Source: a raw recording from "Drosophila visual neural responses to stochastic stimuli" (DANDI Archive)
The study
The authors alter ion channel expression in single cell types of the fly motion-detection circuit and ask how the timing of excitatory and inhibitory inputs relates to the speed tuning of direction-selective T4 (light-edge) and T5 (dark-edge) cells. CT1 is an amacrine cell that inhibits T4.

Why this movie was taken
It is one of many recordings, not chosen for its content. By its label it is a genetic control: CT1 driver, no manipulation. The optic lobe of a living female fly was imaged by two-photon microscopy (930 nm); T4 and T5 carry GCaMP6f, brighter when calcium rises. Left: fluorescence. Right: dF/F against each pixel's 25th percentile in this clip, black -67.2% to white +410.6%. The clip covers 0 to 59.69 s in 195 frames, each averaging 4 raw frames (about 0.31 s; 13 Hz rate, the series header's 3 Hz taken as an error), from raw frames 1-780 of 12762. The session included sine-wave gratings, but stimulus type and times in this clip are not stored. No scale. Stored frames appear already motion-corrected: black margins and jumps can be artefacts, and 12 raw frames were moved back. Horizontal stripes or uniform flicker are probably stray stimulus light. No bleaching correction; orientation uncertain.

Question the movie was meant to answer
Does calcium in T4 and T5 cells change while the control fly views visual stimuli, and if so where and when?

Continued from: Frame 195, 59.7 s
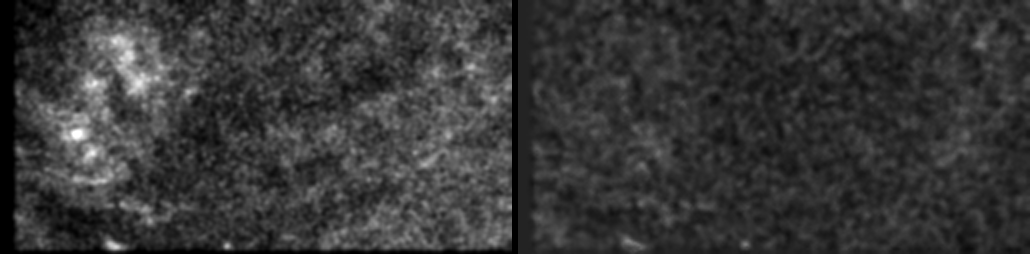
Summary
T4 and T5 neurons combine excitation and inhibition with different timing, so preferred motion depolarises them and admits calcium, which GCaMP6f reports. Their columns map visual space, so a moving edge should activate neighbours in turn.

The first 8 s show only registration shifts and settling tissue. Calcium then swept through the neurites four times. The first two waves, from 11.7 to 13.5 s and from about 24.3 to 25.5 s, ran away from the resting-bright neuropil; the last two, from 32.6 to 35.4 s and from 46.2 to 47.7 s, ran toward it. All four crossed the chain at similar speed, equal to within about 11%, with a weaker wave in the same direction across the unlabelled strip. Most clumps fell to about half in 0.3 s, within GCaMP6f's own decay; those beside the dark gap kept a slow tail after the third wave. A small local response came at 52.6 s, and a weak one at 57.5–59.7 s repeated the pattern of 8.6–9.5 s. Between episodes these neurites lay near baseline.

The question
Yes for calcium, in part for the stimulus. Calcium in T4/T5 neurites clearly changes, mainly in four sweeps along dim neuropil, with weaker ones across the unlabelled strip and strong signals beside the dark gap at 11.7 and 35.1 s. The frames at 12.9, 25.2, 33.8 and 46.8 s show this best. Five other control flies of the dataset are quiet for the first 8 s or so and respond near the same times, with the first two sweeps running one way and the last two the other way, except one second sweep too weak to judge. Visual drive by a shared sequence of moving edges or bars is therefore by far the likeliest cause. Stimulus form and times are not stored, so direction or speed tuning and CT1's part cannot be tested. T4 cannot be told from T5, the layers are unidentified, and tissue shifts weaken smaller changes. The frame at 0.0 s is unusable as rest.

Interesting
1. Direction went with place. Both outward waves used the strip farther from the unlabelled one, both inward waves the strip bordering it, while the tissue moved far less than the offset. These could be neighbouring lobula plate layers, which hold T4/T5 axons with opposite preferences [PMC5582866]. I am fairly sure of the offset and less sure of the layers. Test: image with a layer marker while moving edges in opposite directions.

2. The clumps beside the dark gap opened the first wave and closed the third, but hardly took part in the second and fourth. Each direction thus came twice, once with and once without them. A light and a dark edge, driving T4 and T5 respectively, is one guess, with low confidence. Test: label T4 or T5 alone and show light and dark edges separately.

3. The resting-bright clumps rose by only about 20–50% when a wave reached them, against several hundred percent in dim neurites. They may hold more sensor or resting calcium, or be another compartment; a small depth change may add to the rise. Test: co-express a calcium-insensitive fluorophore and map receptive fields.

